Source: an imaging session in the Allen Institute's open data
# Inhibitory neurons in visual cortex tell a grating from its upside-down twin, and running recruits them in order

Turn a pattern of stripes upside down and its orientation is unchanged. A mouse learning to report changes of orientation has no use for the difference. Yet in the primary visual cortex (V1) of this mouse, more inhibitory neurons told one grating from its upside-down twin than told apart any two gratings at right angles. The mesh of inhibitory axons and dendrites around them carried a smooth map of that difference. A second pair of twins was barely distinguished.

This fine visual detail rode on a much larger signal. Running raised the activity of nearly nine in ten cells, in an order that could be predicted from how each cell responded to a flash. And once, when the hour of flashes ended, the population climbed to its running level while the mouse stood still.

## The circuit and the experiment

Cortical inhibition comes from several families of cells. Parvalbumin (PV) cells inhibit the bodies of excitatory neurons, and somatostatin (SST) cells inhibit their dendrites. VIP cells mainly inhibit SST cells, which inhibit them in return. Layer 1 holds further types, including neurogliaform cells. Here all families carried the same calcium indicator, jGCaMP8s, so every family name attached to a cell below is a guess.

The Allen Institute imaged eight planes of V1, from 30 to 324 µm deep and each 400 µm wide, about 11 times a second. They held 480 inhibitory cell bodies once seven possible duplicates were set aside. Activity is given as the percentage change in fluorescence (ΔF/F).

The mouse, a male of four and a half months, was head-fixed on a running disc and at an early stage of training. A grating appeared for a quarter of a second every three quarters of a second, 4,802 times in all. On 150 occasions it turned by a right angle, and a prompt lick could earn water. There were four gratings: 0° and 180° shared one orientation, and 90° and 270° shared the other. A grating never changed directly into its twin.

## Cells distinguish gratings of the same orientation

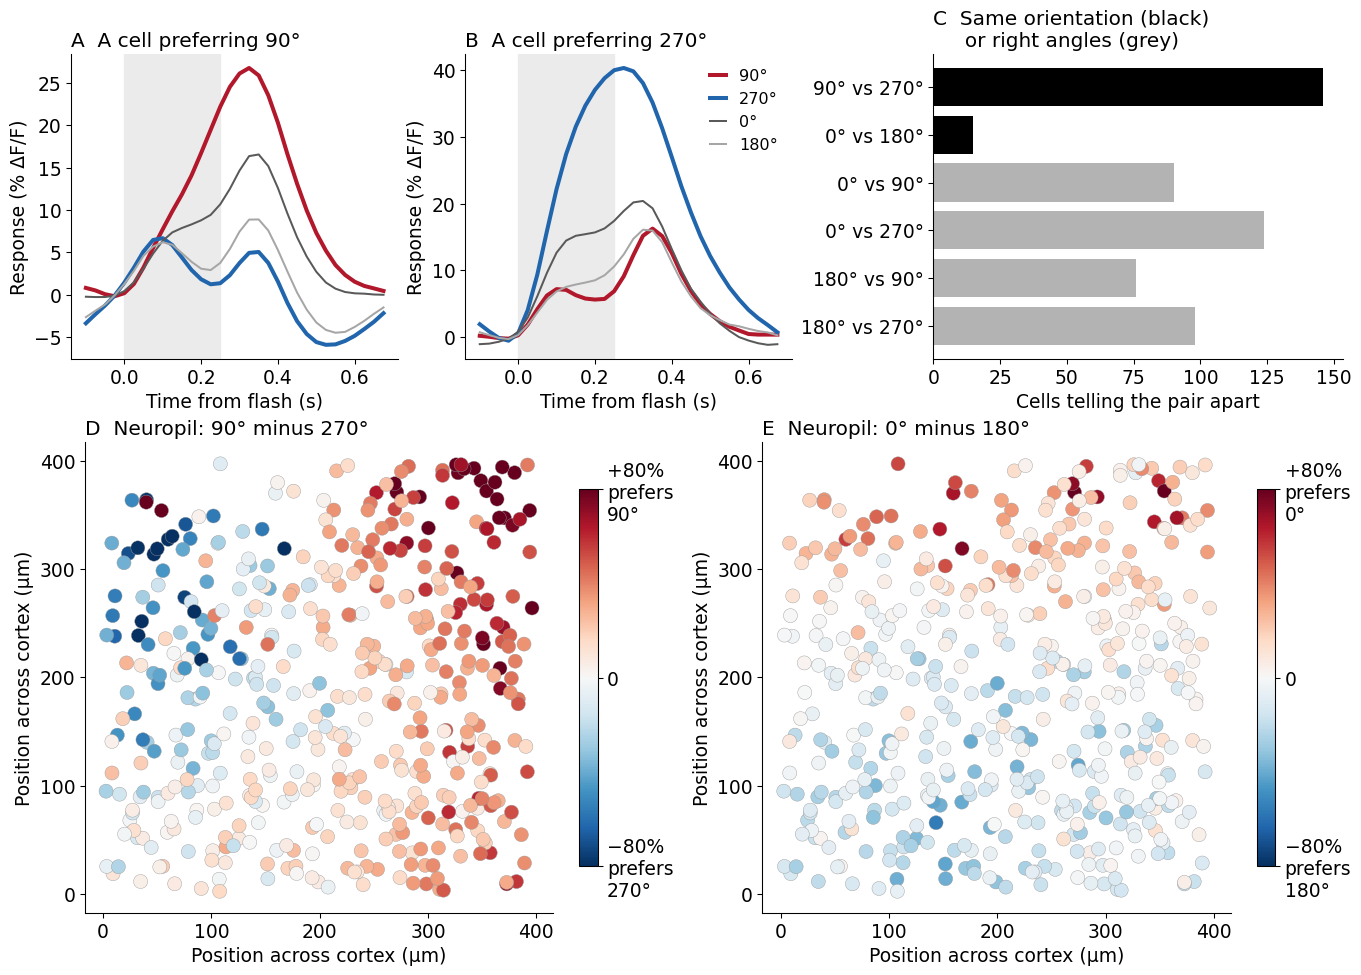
The 90° and 270° gratings drew different responses from 146 cells, or 30% (p < 0.001 each; fewer than one cell on average with shuffled labels). Of these, 91 responded more positively to 90° and 55 to 270°. Panels A and B show two strong examples. The four right-angle pairs separated 76 to 124 cells each, and the other twins only 15 (panel C).

Most preferences were modest. Among the 100 cells most clearly excited by flashes, 18 responded at least twice as strongly to one twin as to the other. With twins averaged together, only five had a twofold preference for one orientation. The preferences between 90° and 270° were stable, correlating at 0.72 between the first and last thirds of the hour, and the counts already allow for running speed and slow drift.

The likely explanation is stripe position. Unless a grating is symmetric about its centre, a half turn moves its light and dark bars. A cell fed mainly by inputs that signal darkening at one spot will then respond more to whichever twin puts a dark bar there. The images themselves were not available, so this is an inference.

Inhibitory cells in mouse V1 are known to be weakly tuned for orientation (for example Bugeon et al., 2022, Nature), probably because they pool neighbours with mixed preferences. Mouse V1 also has patches dominated by responses to light or to dark (Tring et al., 2022, Nature Communications). Pooling within such a patch could erase orientation while preserving the difference between light and dark.

## The inhibitory mesh maps the difference between twins

If stripe position is the cause, preference should change smoothly across the cortex, because neighbouring points in V1 view neighbouring points in space. Stripes at right angles should also give gradients running in roughly perpendicular directions. The neuropil, the mesh of labelled processes around each cell, met both expectations (panels D and E, one dot for each cell's surroundings, coloured by preference as a share of the local flash response).

It preferred 270° on one side of the field and 90° on the other. Over 400 µm, the swing was about as large as the neuropil's whole average response to a flash. The difference between 0° and 180° formed a second gradient, about half as steep, at 76° to the first. Both gradients recurred in all seven planes from 80 to 324 µm, each keeping its direction to within 15°. At 30 µm the first was largely missing. Stray screen light would hardly reverse its preference across the field. The second gradient is less secure, because the flash response itself fell more than threefold along the same axis. Without scaling by that response, it was about a third as steep as the first and its direction varied more between planes.

Cell bodies followed the map loosely. In the third of the field at one end, about three quarters of selective cells favoured 90°, against about half at the other end. Their preferences were their own: 42 of the 146 opposed the surrounding neuropil, and 145 kept the same preference whether or not its glow was subtracted.

One result fits less neatly. Few cells distinguished 0° from 180°, and preferences for this pair held poorly across the hour (correlation about 0.3). Eye movements might be responsible. Head-fixed mice shift their eyes mainly horizontally, by 10 to 20 degrees (Meyer et al., 2020, Current Biology). In the published version of this task, each bar is 12.5 degrees wide (Garrett et al., 2020, eLife). If 0° and 180° were the vertical gratings, such shifts would scramble their bars on the retina and leave horizontal bars in place. Eye position was not available to test this guess.

## Flashes excite deep cells and suppress many shallow ones

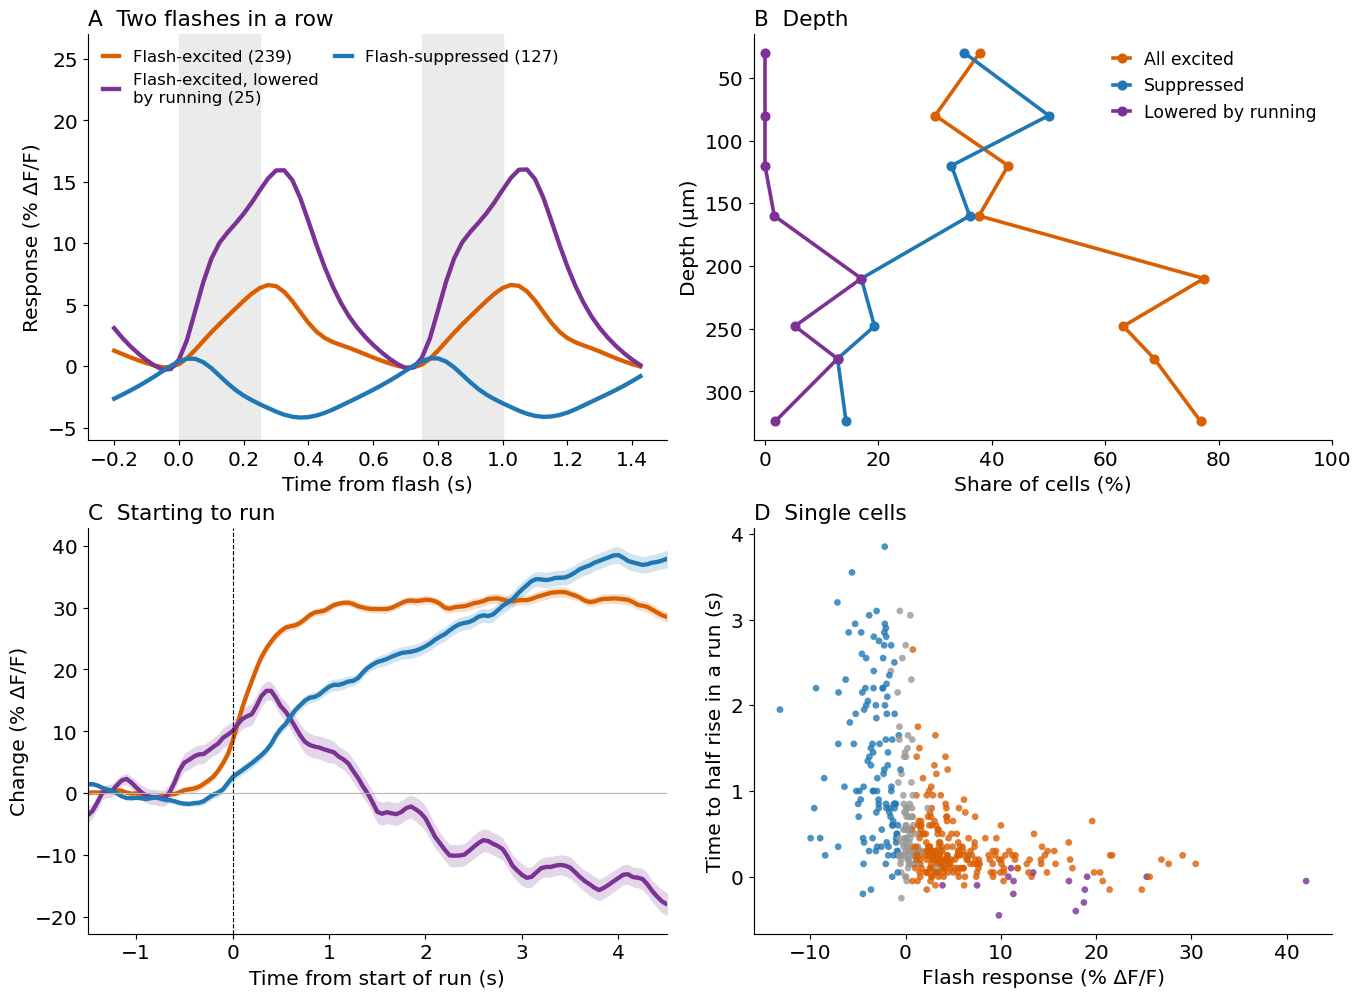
Flashes excited 264 cells (55%), by a median of 4.5% ΔF/F, with a peak about 0.3 s after onset. They suppressed 127 (26%), by a median of 2.8%. The suppressed cells reached their trough near 0.4 s and then climbed through the grey interval until the next flash arrived (panel A).

The balance shifted between 160 and 210 µm (panel B). Above that step, 37% of cells were excited and 39% suppressed. Below it, 71% were excited and 15% suppressed. The microscope's two light paths also divide at this depth, which may sharpen the step. The number of suppressed cells is uncertain, because the surrounding neuropil brightens with each flash and subtracting it can exaggerate a dip. Fifty cells were clearly suppressed with no subtraction at all, and 42 of them lay above the step.

The mouse often braked and licked in time with the flashes, but both kinds of response persisted during continuous running without licks. Running enlarged both. Average excitation grew from 3.2% at rest to 8.2%, and average suppression from 1.7% to 5.0%. Many of the weaker excitatory responses disappeared at rest, and suppression was then about as common deep as shallow.

The shallow, suppressed cells resemble VIP cells, which ramp up between familiar images and fall at each image onset (Garrett et al., 2020). High-contrast gratings also suppress VIP cells while driving SST cells (Millman et al., 2020, eLife). The rarer Sncg family is suppressed by gratings too (Bugeon et al., 2022). A plausible circuit is that each flash recruits deeper PV and SST cells, which briefly inhibit the shallow cells. The ramp is evidently present at this early stage of training, although it could reflect recovery from inhibition as easily as expectation.

## Running recruits the same cells in a fixed order

Running, with the arousal that accompanies it, raised activity in 411 cells (86%), by a median of 28% ΔF/F, about six times the typical excitation by a brief flash. In held-out stretches of the recording, running predicted 21% of the median cell's variance. The timing and identity of the flashes predicted 2%. Broad recruitment of inhibitory families by running is well known (Pakan et al., 2016, eLife).

The order of recruitment was more surprising (panels C and D). Across 68 starts from rest, most of them late in the session, flash-excited cells reached half their rise in a median of 0.25 s, about as fast as the mouse accelerated. Flash-suppressed cells took 1.2 s. They were still climbing three seconds in, after speed had levelled off.

Each cell kept its place in this order between alternate starts (rank correlation 0.91). The more a flash excited a cell, the sooner running recruited it (rank correlation −0.65 between flash response and rise time). The relation held within every plane, and it was no weaker without neuropil subtraction (−0.72).

Much of the slowness is probably calcium accumulating, since slow cells also faded more slowly after a stop. In estimated firing, the order remained but the lag between the groups shrank to about 0.35 s. From the first to the fourth second of a run, the extra firing of excited cells fell by about half, while that of suppressed cells grew by a quarter. One possible mechanism is that excited cells follow a quick burst of local or thalamic excitation, while suppressed cells follow a sustained arousal signal such as acetylcholine. If so, the source of inhibition in V1 shifts during the first seconds of a run.

## A small, deep group falls away during a run

With neuropil subtracted, 25 cells (5%) were less active during sustained running than at rest. Twenty-three lay between 210 and 274 µm, where they made up 12% of the cells, and none lay above 160 µm. All 25 were excited by flashes, with a median response of 13%, three times that of excited cells as a whole.

These cells joined the opening burst of a run, rising by 12% in the first second. By three to four seconds they had sunk to 14% below their starting level (purple in panel C). Their flash response was untouched, at about 16% both at rest and while running. Their background activity sank while their visual signal stayed intact.

The decline was present in all 25 without neuropil subtraction. The fall below the resting level is less secure. These cells were dim and their surroundings brightened during a run, so that uncorrected, almost all were still above their starting level at three to four seconds.

Their decline mirrors the climb of the flash-suppressed cells, as expected if VIP cells gradually inhibit a subset of SST cells. Some SST and PV types are known to be most active at rest (Bugeon et al., 2022). The recording cannot show a connection, however. Net suppression by running, as in the textbook picture of one inhibitory family shutting down another, appeared in only about one cell in twenty.

## When the flashes ended, inhibitory cells surged without running

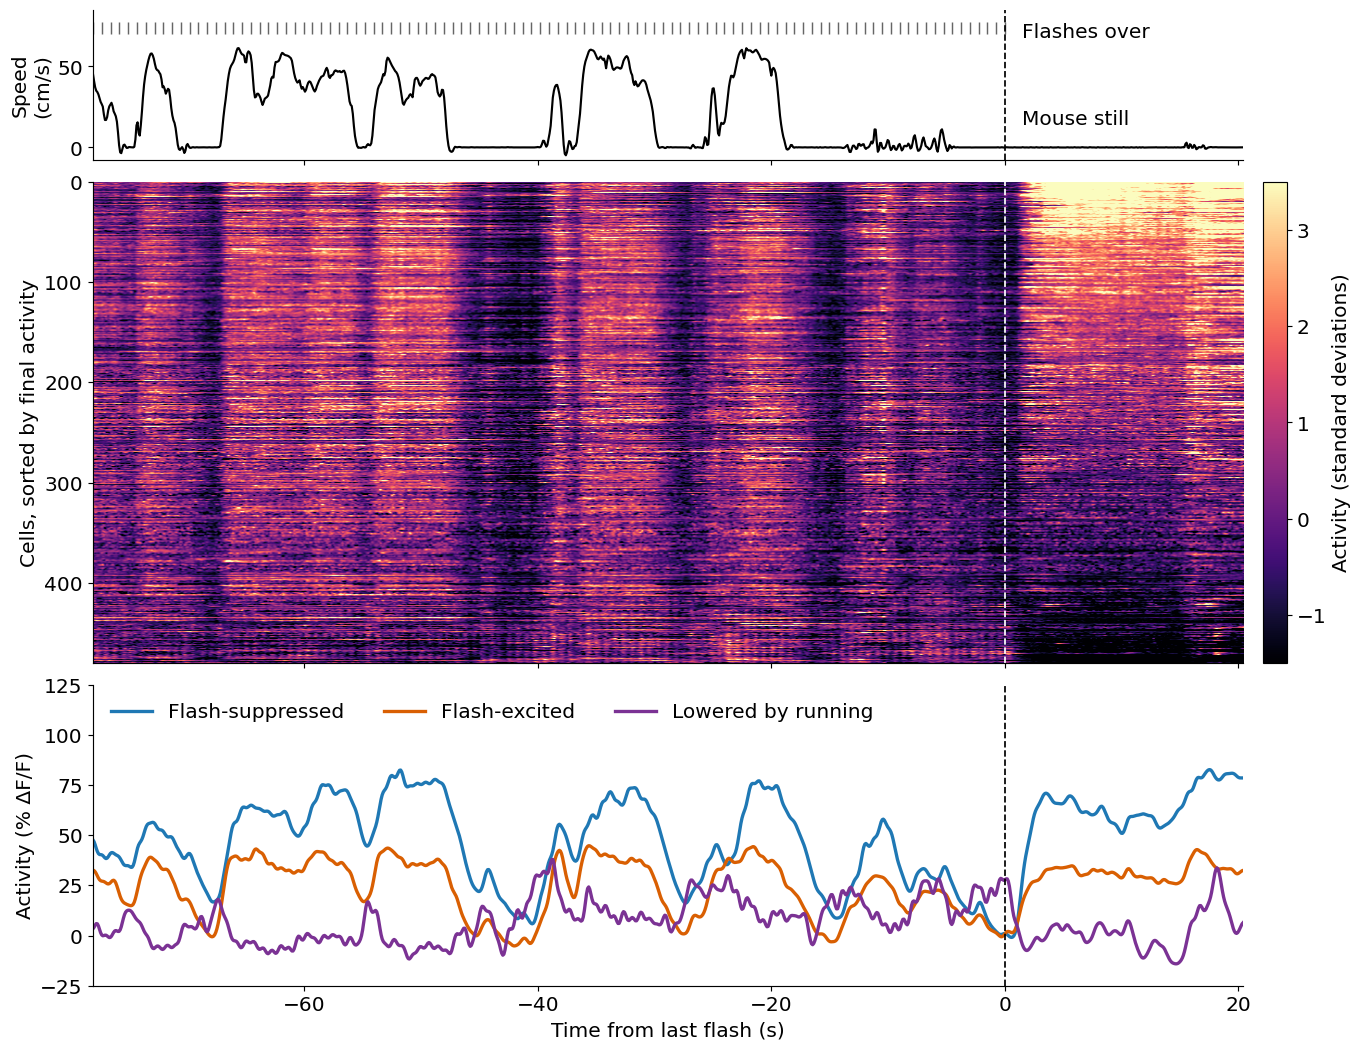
Imaging continued for 20 s after the last flash. About a second after that flash began, just after the next one was due, the population started to rise. It was halfway up by 1.5 s. From 3 to 15 s, with the disc motionless and no licks recorded, mean activity stood at 39% ΔF/F, up from 3% just before. Running late in the session gave 38%. None of 46 long rests during the task exceeded 11%.

For 61 cells these were the most active 12 seconds of the whole hour, and for 33 others the least active. Other 12-second stretches typically held the record for no cell, and never for more than 29. Flash-suppressed cells rose from 6% during late rests to 61%, while 21 of the 25 cells lowered by running fell.

The surge was no simple replay of running: across cells, the two patterns correlated at only 0.33. Nor was it only a release from visual suppression, since 37 of the 61 record-setting cells were ones that flashes excited. The stimulus-free period before the task showed nothing comparable. During a few still seconds there, the suppressed cells stood at 10% or less.

VIP cells are known to ramp up when one expected image is omitted (Garrett et al., 2020). The surge may be a prolonged form of that response, joined by arousal at the breaking of an hour-long rhythm. It happened only once, though. A free reward had arrived about four seconds before the last flash, and an unlogged change in the screen or apparatus cannot be excluded. It does show that the population can reach its running level without locomotion.

The cells' usual partnerships did not need a stimulus, but they weakened in the surge. In the 20 s before the task, the pattern of fast correlations between cell pairs matched the pattern during the task at 0.52, against about 0.7 for equally short samples of the task. The mouse was moving for half of that time, which may explain part of the match. During the surge the match was only 0.2, against 0.4 for ordinary rests. Shared stripe preference added almost nothing to a pair's correlation, so coupling probably reflects cell type and shared state inputs more than shared visual preference.

## The change signal outlasts the mouse's performance

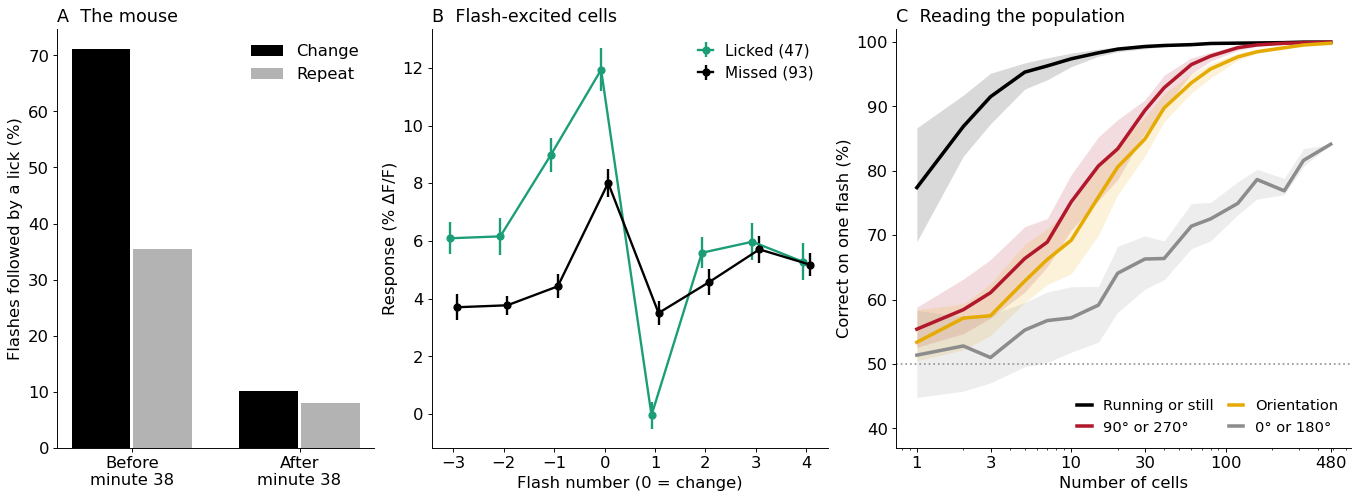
The mouse was an impatient novice and aborted 85% of trials by licking early. For about 38 minutes it ran, stopped and licked in a cycle of roughly 2.4 s. It was doing more than guessing, since it licked after 71% of changes and 35% of comparable repeats. Then it switched to alternating sprints and rests, and those rates fell to 10% and 8% (panel A). Nearly all late contacts with the spout came during sprints and may not have been true licks.

The cells went on registering changes. A new orientation increased the response of 75 cells and reduced it in eight. Among flash-excited cells, the average response rose from 5.9% on the preceding flash to 9.4%. The population ranked a change above a repeat in 99% of held-out comparisons before the switch and 98% after it. It did equally well for changes that drew a lick and changes that were missed.

Responses were larger when the mouse licked, 11.9% against 8.0%, but they were already larger on the flash before (panel B). The mouse was running before 81% of the changes it answered and only 22% of those it missed. Allowing for running and time in the session shrank the gap to about one point, within the range of chance.

The extra response probably arises because a new grating engages inputs that have not adapted. It appeared in a stationary mouse and without reward. The late failures thus seem to lie in the use of the signal, which was still present in V1.

## Three cells report running, and forty report orientation

Three randomly chosen cells were enough to tell clear running from rest on 92% of held-out flashes (panel C), or about 78% with starts, stops and slow movement included. Reading orientation at 90% took about 40 cells. The task-irrelevant difference between 90° and 270° was as easy as a single right-angle pair, with 30 cells giving 89%. The whole population exceeded 99% on both, but reached only 84% for 0° against 180°.

Few cells were idle. Eighty-nine had no average flash response, yet together they gave orientation at 91%, because some were weakly selective among the gratings. Only 55 cells (11%) had no clear response to any grating or to a change. They were dimmer than the rest, so faint responses may have been missed. Running excited 52 of them.

In this one mouse, then, the state of the animal was broadcast to almost every inhibitory cell, probably through shared inputs. Visual information was spread thinly across many cells. For one of the two orientations, it separated the twins, probably by where their bars fell, as well as it separated gratings at right angles. Whether further training tilts that balance towards orientation, the only feature that earns water, is a question for later sessions.

